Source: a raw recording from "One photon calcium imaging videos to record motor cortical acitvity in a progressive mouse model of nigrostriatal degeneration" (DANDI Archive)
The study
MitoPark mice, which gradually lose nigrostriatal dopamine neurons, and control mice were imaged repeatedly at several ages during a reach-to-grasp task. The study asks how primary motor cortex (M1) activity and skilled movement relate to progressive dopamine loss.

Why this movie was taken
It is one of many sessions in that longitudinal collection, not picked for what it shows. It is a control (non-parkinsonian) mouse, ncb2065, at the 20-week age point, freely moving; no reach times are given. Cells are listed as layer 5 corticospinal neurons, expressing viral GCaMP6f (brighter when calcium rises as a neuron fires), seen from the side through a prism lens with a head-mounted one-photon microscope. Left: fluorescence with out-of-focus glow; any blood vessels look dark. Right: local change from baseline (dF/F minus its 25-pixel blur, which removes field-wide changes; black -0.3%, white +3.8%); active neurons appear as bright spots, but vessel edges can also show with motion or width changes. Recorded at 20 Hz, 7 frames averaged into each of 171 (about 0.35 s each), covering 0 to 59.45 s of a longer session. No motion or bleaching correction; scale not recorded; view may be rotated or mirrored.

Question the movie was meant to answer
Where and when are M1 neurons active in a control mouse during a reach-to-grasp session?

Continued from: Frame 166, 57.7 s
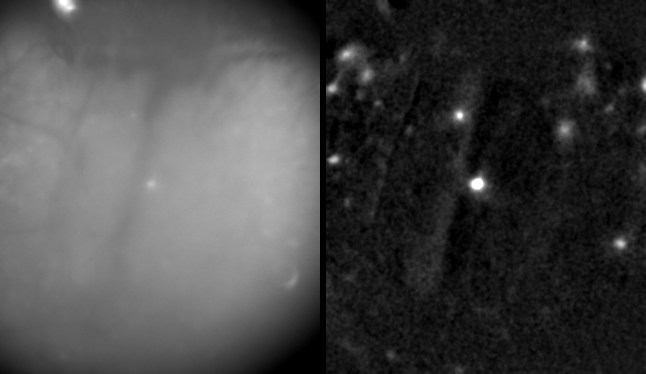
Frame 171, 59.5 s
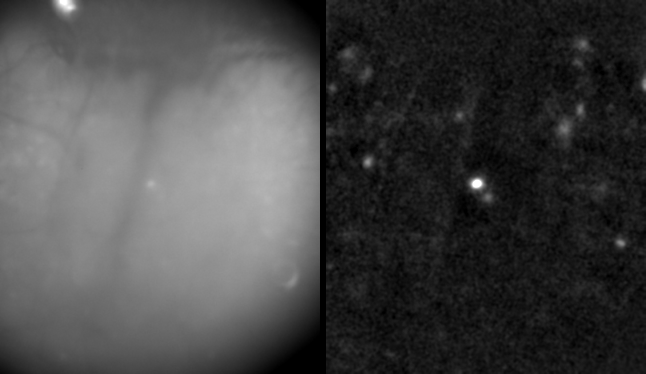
The dominant corticospinal neuron beside the broad vessel keeps firing as activity drains from most others. Its soma still saturates the dF/F display at 59.5 s, but its raw signal has fallen by about 30% since 58.1 s and its bright area by nearly half. That is slower than most cells here lose their calcium signal, so it probably continues to spike at a lower rate after almost 6 s. A dimmer neighbour joins at 58.1 s, strengthens by 58.8 s and then weakens. Its separate soma and different time course favour a second neuron over scattered light, perhaps sharing local input. The vessel edges fade and return at 58.8 s without the dominant cell following them, which favours firing over movement.

The recurrent neuron between the vessels loses about half its signal by 58.4 s and fades further, as after a short burst. Near the thin vessel, a hazy cell peaks around 58.4 s and an adjacent soma fires at 59.1 s, then dims. At the opposite margin the lower soma fades, while a compact cell switches on at 59.1 s.

The minute ends as it began, with sparse, rotating firing of very different durations. Without reach times, its link to movement remains untested.

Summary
Layer 5 corticospinal neurons carry M1 output to spinal circuits. Firing opens calcium channels and brightens GCaMP6f, so these averaged frames report recent bursts, not single spikes. In this control mouse, activity stayed sparse and kept rotating among cells: of the sites that lit up away from the field edges during the minute, about 9% were bright at once on average and never more than about 20%. A few neurons fired at 0 s. A local cluster became active together at 9.8 s, and a broader, staggered recruitment at 15.4 to 16.8 s collapsed within about 2 s. Three neurons burst together at 28.0 s. Separated cells brightened together at 35.7 and 38.5 s. The population was especially quiet near 46.9 and 53.2 s.

Most brightenings lasted about 1 to 2 s, whereas an elongated margin neuron stayed active for about 9 s from 12.6 s. The neuron beside the broad vessel climbed from 53.9 to 57.7 s and was still firing at the end. Shared input could start the joint episodes, but their number is no greater than expected if each cell kept its own rhythm independently, so coincidence is enough to explain them. Vessel streaks follow sideways shifts of the tissue, with little change in vessel width, so they report movement rather than blood volume. The number of active cells does not follow these shifts.

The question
The movie answers this partly. It shows where and when many M1 neurons are active: near the thin vessel (16.1 s), between the vessels (about ten times from 16 s on, strongest at 31.8 to 32.2 s), beside the broad vessel (0.0, 43.0 and 59.5 s) and along the opposite margin (16.1 and 43.0 s). Strong signals lie mostly nearer the upper tissue edge, but neurons farther from it also fire strongly (16.8 to 18.5 s and 48.3 to 52.5 s). The movie does not show which activity accompanies reaching or grasping, because it has no reach times or behaviour. Signals near vessels or tissue edges are less certain, anatomical orientation is unknown, and silent or out-of-focus neurons may be missed. One control minute also cannot show an effect of dopamine loss.

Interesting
1. The same sites reactivate with different patterns. The soma beside the broad vessel is bright at 0.0 s, for about 8 s from 39.2 s and from 53.5 s to the end, whereas the one between the vessels fires repeated short bouts, often 3 to 4 s apart between 16 and 44 s. The teardrop neuron of 0.0 s returns only at about 55 s. Neurons of one projection class may therefore give sustained, repeated or rare output. Confidence is moderate, because overlapping cells are possible. Motion-corrected cell extraction aligned to behaviour would test this. In another mouse study, corticospinal neurons associated with successful precision pulls became active in a temporal sequence (PMC10175564), so alignment could reveal order that this minute hides.

2. Separated neurons brighten together but fade separately (35.7 to 40.6 s). Two of them recur in both episodes, but a different neighbour joins the second time. They may share a start signal but not a stop signal. Confidence is low, since chance overlap is enough to explain the population's joint activity in this minute. Shuffled-time statistics over whole sessions would test it, followed by silencing thalamic or cortical inputs.

3. Thin processes brighten with some somata and disappear sooner (28.0 to 29.7 s, 49.3 to 50.4 s), and one follows much the same course in two bursts of the same soma (10.1 to 10.8 s and 53.9 s). Several run toward the tissue edge and others away from it, so both apical and basal dendrites may be involved. In layer 5 neurons of visual cortex, calcium signals fade more slowly in the soma than in dendrites (PMC6974354), which fits the order seen here. Confidence is moderate for a neuronal process and low for its type. Two-photon imaging of identified somata and dendrites, with a structural marker, would test it.

